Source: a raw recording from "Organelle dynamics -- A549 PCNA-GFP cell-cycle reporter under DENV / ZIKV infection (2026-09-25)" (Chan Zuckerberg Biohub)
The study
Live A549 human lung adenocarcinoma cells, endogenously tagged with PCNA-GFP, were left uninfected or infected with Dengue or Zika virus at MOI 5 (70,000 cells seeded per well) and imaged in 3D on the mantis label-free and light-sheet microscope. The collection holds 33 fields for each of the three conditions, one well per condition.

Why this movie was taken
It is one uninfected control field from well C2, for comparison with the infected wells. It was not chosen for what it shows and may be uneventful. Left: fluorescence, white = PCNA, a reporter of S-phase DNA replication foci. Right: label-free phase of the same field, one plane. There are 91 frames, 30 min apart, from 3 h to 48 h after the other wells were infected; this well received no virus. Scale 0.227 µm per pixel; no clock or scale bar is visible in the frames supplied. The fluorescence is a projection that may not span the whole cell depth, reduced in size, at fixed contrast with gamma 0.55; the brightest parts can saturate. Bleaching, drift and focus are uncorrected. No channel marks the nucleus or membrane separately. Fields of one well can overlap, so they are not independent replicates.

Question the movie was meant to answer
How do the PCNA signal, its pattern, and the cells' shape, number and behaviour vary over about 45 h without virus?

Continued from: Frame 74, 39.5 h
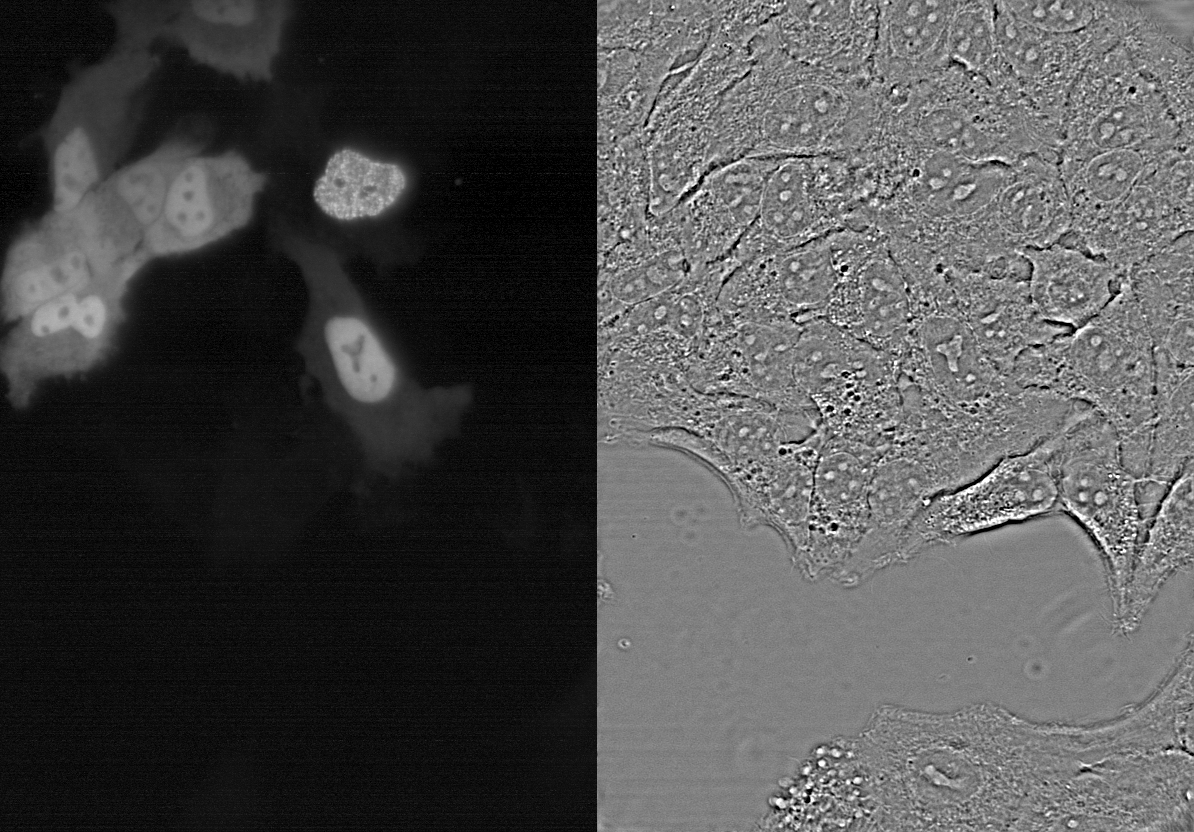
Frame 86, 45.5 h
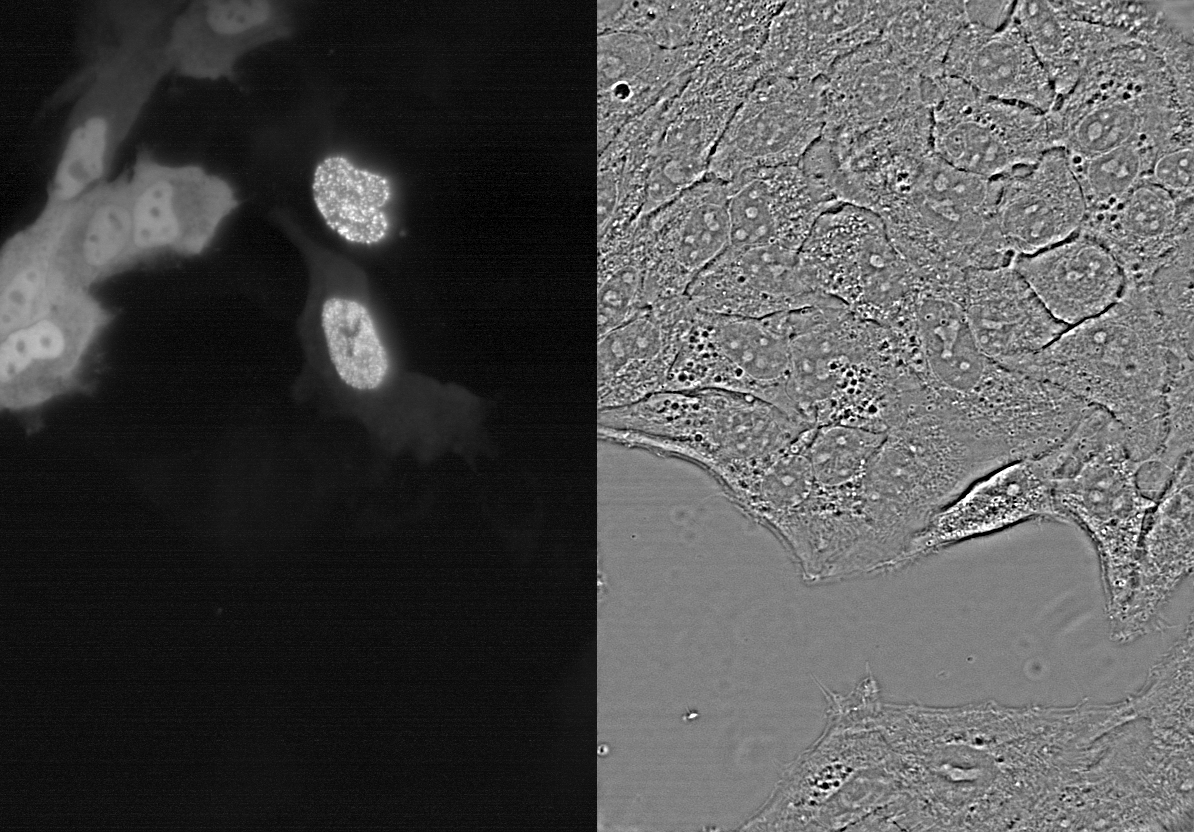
The lower sister finally begins replicating its DNA, so its long quiet period was a prolonged G1 rather than a permanent arrest. Its PCNA is nearly smooth at 40 h but gathered into bright patches by 40.5 h, roughly 27 h after birth and 8.5 h after its sister. The patches give way to finer, more evenly spread foci by about 42.5–43.5 h. Its sister and the older pair also began S phase with coarse patches, so this is probably how early-replicating domains fire in these cells rather than DNA repair.

The upper sister is still in S phase 13–14 h after its foci appeared. From about 44.5 h its foci grow brighter and coarser and line the notched nuclear rim, suggesting a move toward later-replicating chromatin.

The four daughters born by 26 h still show no foci after about 19.5 h, so G1 is long in this family as well, without virus.

Another PCNA-dim cell rounds in the sheet at 40.5 h and is two blebbing cells at 41 h. Dark vacuoles become more noticeable in several phase-visible cells. On the opposite patch, the respread cell's bright beads at its rim disappear by 41.5 h as blebs are resorbed, while a separate cluster of dark vacuoles, already present at 40 h, remains inside it.

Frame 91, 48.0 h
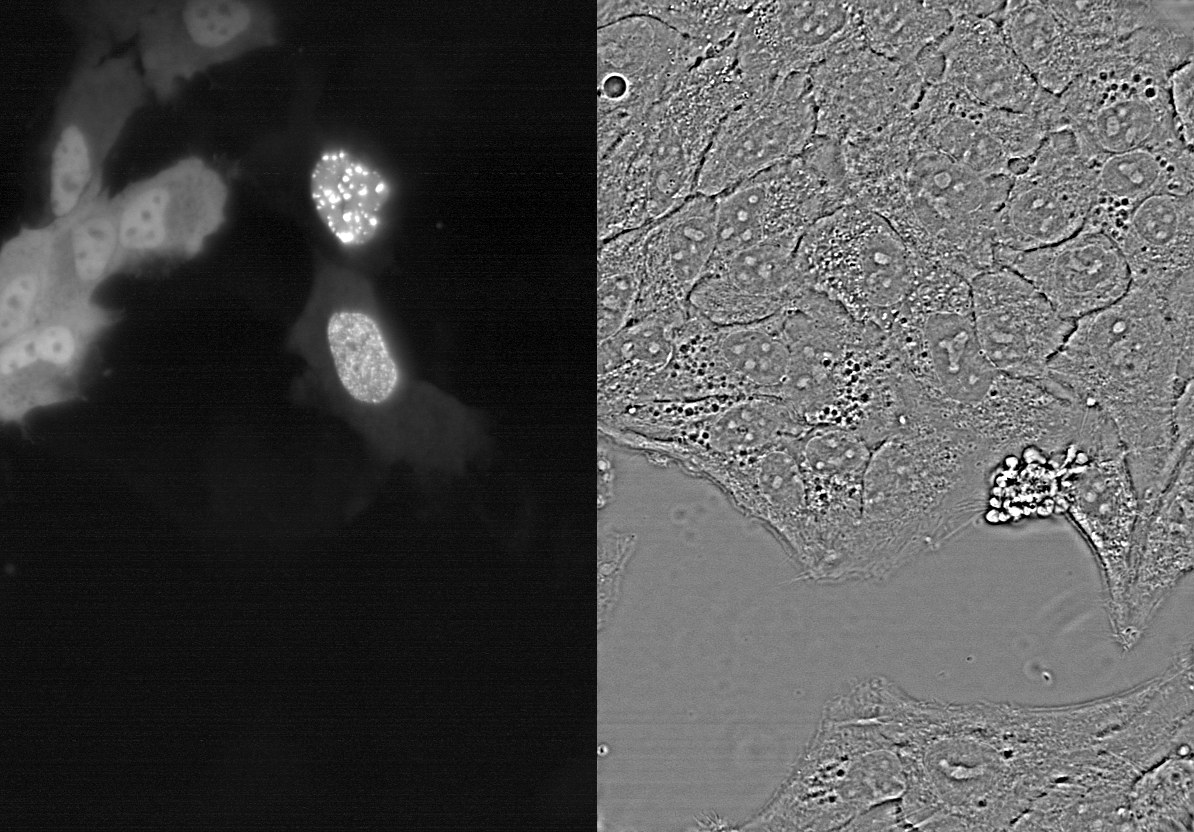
The upper sister reaches late S phase. Between 46.5 and 48 h, its many PCNA foci merge or are replaced by fewer, brighter clumps inside the nucleus and along its rim, as expected when the remaining polymerases copy late-replicating heterochromatin. It is still replicating about 16 h after its foci appeared, longer than the roughly 13 h seen in the older pair. The lower sister keeps fine, widespread foci, so it remains earlier in S phase, and the four daughters born by 26 h still have none after about 22 h.

A PCNA-dim cell at the island margin collapses abruptly. It is elongated and contracted until 47 h, then by 47.5 h becomes a compact ball of large blebs that persists at 48 h. Apoptosis is likely, since actomyosin contraction drives such blebbing, but a dividing cell blebbed here earlier and the movie ends before its fate is clear. Uninfected cells can therefore show vacuoles, blebbing and perhaps death, so none of these alone would indicate virus.

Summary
PCNA is the sliding clamp that holds DNA polymerases on the template, so its pattern reports each labelled cell's place in the cycle. A cell replicating at 3 h lost its foci by 7.5 h, broke down its nucleus by 13 h and was two daughters by 13.5 h. One daughter began S phase at 32 h and reached coarse late-S clumps by 48 h; the other waited until about 40.5 h. A second pair, probably newborn at 3 h, started replicating at 11–11.5 h, finished by 24–24.5 h and gave four daughters by 26 h. These concentrated PCNA in their nuclei slowly and unevenly and still lacked clear foci at 48 h. Two upper cells replicated from 4.5–5 to 19 h and divided around 22 h. About a dozen PCNA-dim cells also rounded and became two, often blebbing and then keeping bright beads as they respread. One such cell stayed round for some 2.5 h without a clear split. Through division, spreading and probably immigration, cells came to cover about four-fifths of the field instead of about half, leaving a gap before the opposite patch. A marginal cell collapsed into large blebs at 47.5 h, probably dying.

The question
The movie answers partly. Without virus, PCNA cycles between smooth nuclear signal, bright patches at S-phase onset (32 h), fine foci (39.5 h), coarse clumps (48 h) and whole-cell dispersal at mitosis (13 h). S phase lasted about 13–14 h in two pairs and at least 16 h in another cell, G2 about 1–5 h, and G1 from about 8 h to about 27 h. Cells became more numerous and packed, as 3 h and 48 h show, while rounding, vesicles, dark vacuoles and blebbing all occurred; most rounding and blebbing accompanied division. Limits are the few related, labelled cells, cells crossing the field edges, one phase plane and uncorrected intensity. Without infected fields, nothing here shows a virus effect.

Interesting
Sisters born together by 13.5 h entered S phase about 8.5 h apart. Unequal p21, cyclin D or inherited damage could explain this: in RPE1 cells, sisters' G1 lengths correlate only moderately, and often just one sister carries a DNA-damage focus [PMC5364389]. I am confident of the divergence, not its cause. CDK2 and p21 reporters across many sister pairs would test it.

The four daughters born by 26 h stayed without foci for 22 h, against roughly 8 h of G1 inferred for their mothers. Crowding, spent medium or light stress could slow S-phase entry, but in another field of the same well, already confluent, daughters born near 35 h began replicating about 8 h later. A family-specific cause, such as inherited damage, is therefore at least as likely. PCNA cannot separate G1 from quiescence; EdU, Ki-67 and p21 staining of whole families would.

Dark vacuoles became more noticeable by 45.5–48 h, often beside nuclei: dark spots per covered area rose about threefold or more over their 9–27 h level, and they also rose in another control field. They could be lipid droplets or swollen endolysosomes. Phase sharpness rose too, so focus may exaggerate the change and confidence is low. BODIPY and LysoTracker with phase z-stacks would identify them, which matters because flaviviruses are known to alter host lipids.

